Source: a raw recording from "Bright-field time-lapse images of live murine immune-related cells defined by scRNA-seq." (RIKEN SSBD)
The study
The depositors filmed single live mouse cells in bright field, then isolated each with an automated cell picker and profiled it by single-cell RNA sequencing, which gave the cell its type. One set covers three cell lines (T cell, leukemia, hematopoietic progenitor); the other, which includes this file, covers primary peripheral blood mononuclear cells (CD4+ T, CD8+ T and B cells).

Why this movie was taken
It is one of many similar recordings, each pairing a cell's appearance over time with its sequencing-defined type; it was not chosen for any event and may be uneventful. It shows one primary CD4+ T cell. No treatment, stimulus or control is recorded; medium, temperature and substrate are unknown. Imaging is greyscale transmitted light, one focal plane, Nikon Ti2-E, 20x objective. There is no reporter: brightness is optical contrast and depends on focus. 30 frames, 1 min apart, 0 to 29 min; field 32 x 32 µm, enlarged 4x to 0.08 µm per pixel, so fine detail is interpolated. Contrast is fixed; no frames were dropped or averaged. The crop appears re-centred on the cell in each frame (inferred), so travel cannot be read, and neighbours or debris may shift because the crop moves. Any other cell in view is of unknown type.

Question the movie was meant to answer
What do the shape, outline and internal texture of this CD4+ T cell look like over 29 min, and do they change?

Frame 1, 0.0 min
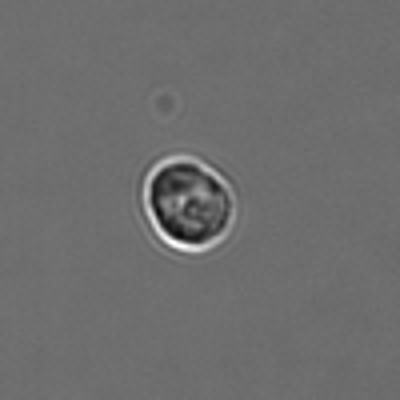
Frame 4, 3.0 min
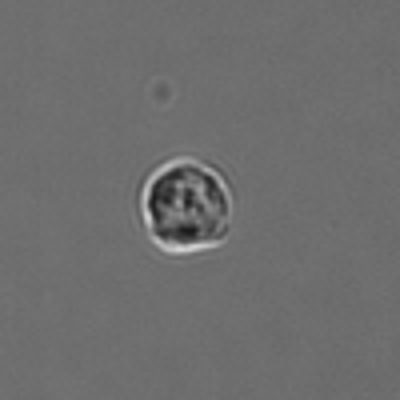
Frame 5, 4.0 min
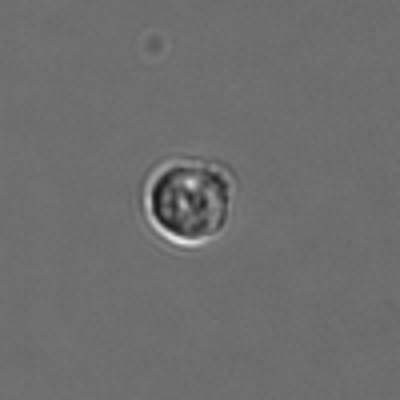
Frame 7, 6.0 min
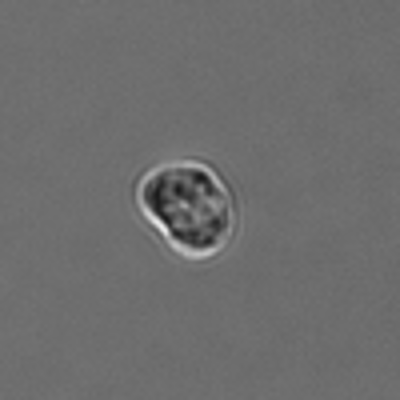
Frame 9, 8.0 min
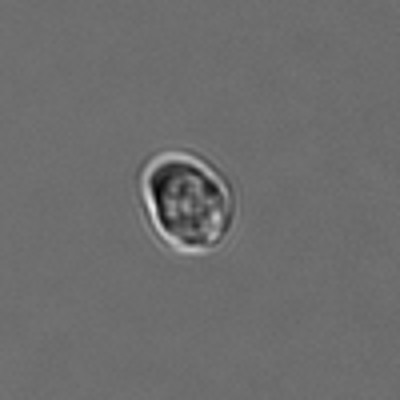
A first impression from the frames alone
A particle may serve as a landmark and suggests the CD4+ T cell moved several micrometres just before its first clear elongation. Seen in frames: a small round defocused particle keeps much the same look at 0-4 min and is fainter at 5 min. Its position relative to the centred cell changes by only about 1-2 µm per minute or less from 0 to 3 min. It then recedes by roughly 3-4 µm per minute from 3 to 5 min and is out of view at 6 min (estimated by eye from the sheets). Inference: if the particle is stuck to the dish or lies in the optics, and the crop follows the cell, the cell made a burst of displacement of about 7 µm or more. That would be about one body length, while it looked nearly round, followed by elongation at 6-7 min. The blurred side with a haze beyond the rim at 5 min faces roughly the inferred direction of travel, and the elongation at 6 min lies within a few tens of degrees of it. The notes treat travel as unreadable. Established knowledge: motile T cells can crawl at several µm/min, but flow, convection, rolling, stage drift, or a drifting particle would give the same relative motion.

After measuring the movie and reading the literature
A T cell drifts past a stationary speck
A speck beside this T cell stays fixed for 5 minutes while the cell moves about 8 micrometres away, part of a roughly 75-micrometre stop-and-go path in the camera's view that is not a burst before a shape change and may be mostly passive drift.

Untested first: no passive tracer or uncropped field is available, so active and passive motion cannot be separated, and after 5 min this movie has no landmark in the dish.

The question was whether a T cell moved about a body length past a speck and then elongated. The speck is real: a defocused ring-like particle in 6 of 30 frames, of constant contrast, receding 6.7 µm between 3 and 5 min. The first reader's step sizes hold; the fading does not.

The crop follows the cell, but a faint static background texture registers on 29 of 29 steps (r 0.53-0.63; mismatched pairs at most 0.34). In that frame the particle keeps its place within 0.07 µm (sd) for 5 min while the cell moves about 8 µm. The landmark assumption is right for that interval.

Re-centring the crop creates the particle's apparent motion; registration undoes this. Could the stage instead have moved? The texture is shared between plates (2 of 15 movie pairs, r 0.85 and 0.69), so it lies in the optics. Against a moving stage, the particle jitters more than its fit error relative to the texture, unlike dust in the optics; a dot in plate5_35 keeps its place for 9 of 9 frames and is absent at that place in plate1_23; and the one B cell had net travel of 1.5 µm. That these specks sit in the sample is inference. Enlargement and averaging do not create shifts of this size.

The move is not a special burst. The cell covered about 75 µm net in the camera frame, with steps up to 8.2 µm/min. The 3-5 min displacement ranks 10th of 28 two-minute windows. Aspect ratio was already 1.20 at 1 min. Speed and elongation are uncorrelated here and in 4 of 5 other movies, and negatively related in plate8_81. Axis and faint margin follow travel no better than shuffled.

Cause is inferred. All 5 of 5 T cells opened travel into one quadrant, three with straightness of at least 0.95; independent crawling should not share a heading, so flow, tilt or rolling of loosely held cells is likeliest. Variable speed, reversals and a still B cell count against purely passive drift, and 1 of 6 cells (plate4_17) does look migratory. I claim nothing beyond these six cells.

The nearest opened paper, PMC10562802, reports intermittently adherent T cells, slow motion when detached and wash-away by flow. What remains is practical: displacement is recoverable from these crops. The decisive check is the uncropped recording with fixed specks and dead cells tracked together.

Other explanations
1) Particle drifts, cell still: excluded for 0-5 min in the camera frame; about 2%.
2) Stage or dish drift. The background belongs to the optics or camera, because movies from different plates share it (plate1_23 with plate5_35 r 0.85; plate4_17 with plate8_81 r 0.69; the other 13 of 15 pairs 0.27-0.38), so texture alone cannot exclude this. Against: the main particle jitters by several times its fit error against the texture, where dust in the optics should follow whole-pixel crop shifts exactly; so it is probably in the sample and the sample stayed still for 0-5 min (inference). In plate5_35 a dot stays fixed for 9 of 9 frames (sd 0.08 and 0.21 µm, crop travel 28.7 µm) but is absent at the same sensor place in plate1_23 (-2.7 versus +1.29). The B cell has net travel of 1.5 µm. About 10% for 0-5 min, 20% for later.
3) Active crawling or swimming dominates: speed fits; shared heading argues against. plate4_17 (1 of 6 movies) has a tail and its axis aligns with travel (0.59 versus null 0.12±0.12, p<0.001); the main cell does not (0.36 versus 0.22±0.11, p 0.11). About 30%.
4) Burst precedes elongation: speed versus aspect ratio at step start or end rho -0.08 and 0.22, p 0.69 and 0.25; faint margin versus travel 0.25 versus 0.22±0.02, p 0.11. Not supported.

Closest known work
Nearest: PMC10562802 (opened in passages). Human naive CD4+ T cells adhere intermittently; adherent cells crawl at about 14 µm/min, non-adherent ones go at about 6 µm/min, consistent with swimming; residual drift or flow washes weakly adherent cells away. Same: T cells displaced at several µm/min, sensitive to drift. Different: human cells, CCL21 and ICAM-1, adhesion imaged, drift controlled. Left as new: nothing biological; only that travel can be recovered from these crops.
PMC11355451 (opened in passages): background alignment to remove stage drift in bright-field time-lapse. Different: uses dish content, whereas this texture is fixed in the optics.
PMC3212573 (not opened, abstract only): amoeboid cells walk, glide and swim.
PMC11520405 (not opened, abstract only): immune cells move faster than 10 µm/min in label-free video.

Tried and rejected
Particle fading at 5 min: rejected. Elongation following speed: no correlation in main; plate8_81 goes the other way (rho -0.40 and -0.42, p 0.03). Faint margin facing travel in main: same as shuffled; it does exceed chance in plate4_17 (0.45 versus 0.03±0.11) and weakly in the non-drifting B cell (0.16, p 0.018).
Shared step-by-step motion between movies: main versus the other five r -0.17 to 0.16, all p above 0.2; but plate3_40 and plate8_81 correlate at 0.41 (p below 0.01, one of 15 pairs), unexplained.
Search for fixed dots in other movies: a clear one only in plate5_35; none in plate4_17; in plate8_81 a weak one (3 frames); plate3_40 gave many shallow hits that are the texture itself and prove nothing; output was cut before plate1_23.
Main particle at the same sensor place in other movies: no overlap found. Registration failed on one step of plate3_40, which was not used.

